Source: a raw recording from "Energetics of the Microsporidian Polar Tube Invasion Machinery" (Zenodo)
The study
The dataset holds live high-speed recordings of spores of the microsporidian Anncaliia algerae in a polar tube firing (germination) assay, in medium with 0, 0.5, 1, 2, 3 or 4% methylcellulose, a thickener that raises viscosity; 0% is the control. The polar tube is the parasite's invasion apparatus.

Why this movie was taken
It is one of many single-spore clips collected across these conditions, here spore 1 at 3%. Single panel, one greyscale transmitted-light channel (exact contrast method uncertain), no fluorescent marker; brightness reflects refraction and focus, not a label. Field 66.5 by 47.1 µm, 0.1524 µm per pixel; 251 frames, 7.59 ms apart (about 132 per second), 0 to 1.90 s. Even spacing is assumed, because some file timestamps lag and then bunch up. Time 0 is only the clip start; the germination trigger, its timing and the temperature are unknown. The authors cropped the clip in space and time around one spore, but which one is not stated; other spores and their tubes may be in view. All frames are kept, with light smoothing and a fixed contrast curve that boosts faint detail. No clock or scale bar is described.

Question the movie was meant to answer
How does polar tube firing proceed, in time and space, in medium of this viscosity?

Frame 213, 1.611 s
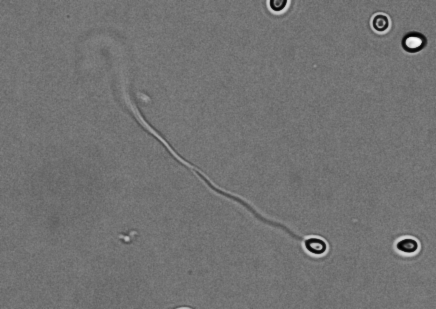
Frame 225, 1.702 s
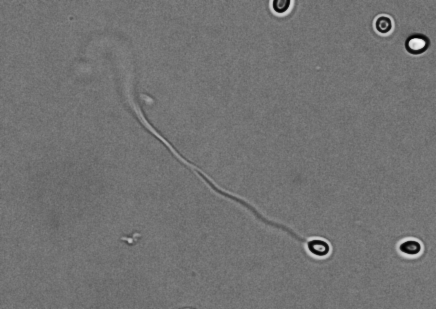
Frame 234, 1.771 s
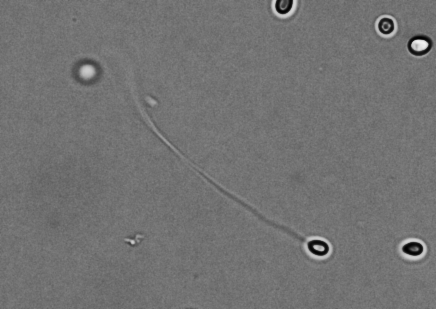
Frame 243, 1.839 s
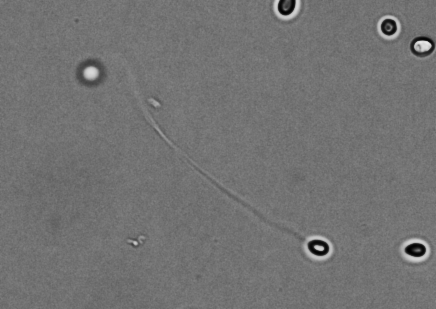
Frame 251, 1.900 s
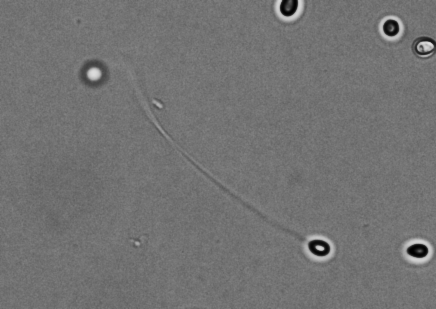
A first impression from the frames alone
The droplet fills in under 0.1 s, implying very fast cargo flow or an unusual filling mode. Seen: the droplet appears at 1.70-1.71 s and its contrast roughly triples by 1.77 s, while its half-maximum width changes only from about 1.6 to 1.8 µm. Inference: a sphere of that width holds about 3 µm³. If the lumen is about 0.1 µm wide (an assumed figure), 45 µm of tube holds only about 0.35 µm³. Most of the droplet would then have to pass along the tube in about 80 ms, at millimetres per second, or the tube must dilate, the droplet must swell with water, or defocus must exaggerate its size. Contrast rising at nearly constant width is not simple inflation of an in-focus sphere.

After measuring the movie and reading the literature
Parasite's cargo droplet appears within a tenth second
In three of the four recordings that show it, a blob of parasite material at the end of the injection tube brightened within about a tenth of a second while the tube faded and straightened; its true volume, and so the speed of flow, could not be measured.

What could not be tested comes first: the true droplet volume, the tube's diameter and the flow speed. The movie is tone-mapped, the droplet lies out of focus, and the tube is thinner than the resolution. My attempt to time cargo along the tube failed: the dimming order was not spore-to-tip.

A microsporidian spore fires a long tube and pushes its living contents through it; they appear at the far end as a droplet. The first reader saw the droplet fill in under 0.1 s at nearly constant width. That is confirmed: contrast goes from about 12 to 90 grey levels between frames 225 and 236, 76 ms for 10-90%, with width about 1.4 to 1.9 µm. No frames are repeated.

The reader's volume of 3 µm³ is not supported. The droplet's profile mostly scales up with a fixed dark ring. A simulated sphere growing at fixed defocus also does this, though its width falls slightly where the real one rises; a constant sphere moving several micrometres into focus does not. Width is therefore probably mostly blur. Focus drifts in this clip, so it may add to the rise.

A fast rise is seen in three of six movies, three of the four with a droplet. In a second 3% spore it takes about 40-90 ms, with some focus change in neighbours. In a 2% spore a bright lump appears in about 30-50 ms with stable neighbours, at roughly 0.5-1.2 µm³ depending on threshold, although part may be rearranged material. A 4% spore makes a fainter body over about 120 ms, its tube still visible. Two clips show no droplet.

In all three fast events the tube dims and straightens at about that time, to roughly half contrast along most of it in two. Droplet growth begins some frames before most of the main tube dims. A cargo-filled tube narrowing as it empties would fit, and electron microscopy of other species finds filled tubes wider than empty ones. With such a tube, or the buckling volume in the source paper, no unusual filling mode is required. Neither cause was tested here.

Smoothing, the contrast curve and the single focal plane could exaggerate size and distort the growth curve. The clip also ends soon after filling. They would not create a fast rise in three separate clips.

The nearest paper opened, PMC7526891, describes droplet emergence with flattening waves; the source describes abrupt nuclear expulsion. What remains new is timing: tens of milliseconds, together with tube dimming, in three events.

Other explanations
1. Constant droplet coming into focus, as the whole cause: about 7%. Against: ring radius holds at 1.63-1.72 µm during a fivefold rise, while a simulated constant 1.6 µm sphere changes ring radius 2.13->1.07 µm from 5 to 2 µm defocus; the 2% lump grows with stable neighbours. For: focus does drift in the main and 3% spore 2 clips; in the same simulation a 1 µm shift (4 to 3 µm) gives a 2.4-fold peak rise for a ring change of 1.83->1.52 µm, so focus may contribute part.
2. Growth at fixed defocus with blur-set width: about 80% as the optical part. For: simulated growth 0.6->2.0 µm at 4 µm defocus keeps FWHM 1.98-2.29 and ring 1.75-1.98 µm while the peak rises 0.004->0.145. Against: simulated width falls slightly as it grows, but the observed width rises 1.42->1.91 µm; optics were assumed.
3. Osmotic swelling as main cause: about 10%. Published sporoplasm enlargement takes minutes; water entry was not tested.
4. Millimetre-per-second flow in a rigid 100 nm tube: about 20%. Compatible with the source's buckling volume, but the dimming-time slope was unusable (r 0.02 and 0.09).
5. Rearrangement of material already outside: likely part of the 2% case (area above threshold fell 2.0->1.37 µm² just before the lump); about 10% for the main movie.
6. Timestamp error: about 5%; even spacing is assumed in the main clip.

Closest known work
Nearest: PMC7526891 (opened, passages): same species and assay; three phases ending in emergence of a round cargo, wave amplitude falling as cargo emerges. What is left: filling time of tens of milliseconds and simultaneous loss of tube contrast, in three events. PMC10942582 (opened, passages): abrupt nuclear expulsion and buckling volume; no droplet kinetics found. PMC10931468 (opened, passages): filled tubes wider, about four times the volume, contracting once emptied, inferred from frozen V. necatrix snapshots; also reports stasis then tube shortening after cargo emerges. PMC10865828 (opened, passages): N. bombycis tubes 120-205 nm with vesicles against 80-110 nm; sporoplasm enlarges over minutes. PMC10468886 (review, opened, passages): tube may widen to 600 nm. PMC7021473 (abstract only): sporoplasm 3.64 µm.

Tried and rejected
Cargo speed from the order of tube dimming: no usable slope (r 0.02 spore-registered, 0.09 background-registered). In the main movie the dimming was latest nearest the spore (233-235) and non-monotonic near 20-25 µm; in the 2% movie the far tube dimmed before the middle (280-284 against 287). Both go against a simple trailing front moving from spore to tip. Droplet patch fits in the 2% and 4% movies were contaminated by existing material or a nearby spore and replaced in a check. The 2% lump's bright area later falls (1.0 to 0.42 µm² by frame 310), so its volume depends on moment and threshold. Defocus simulation is qualitative (assumed NA 1.2, condenser 0.4, index step 0.03) and misses the direction of the small width change. The asinh curve was not inverted, so contrast ratios are not mass ratios. First script crashed.

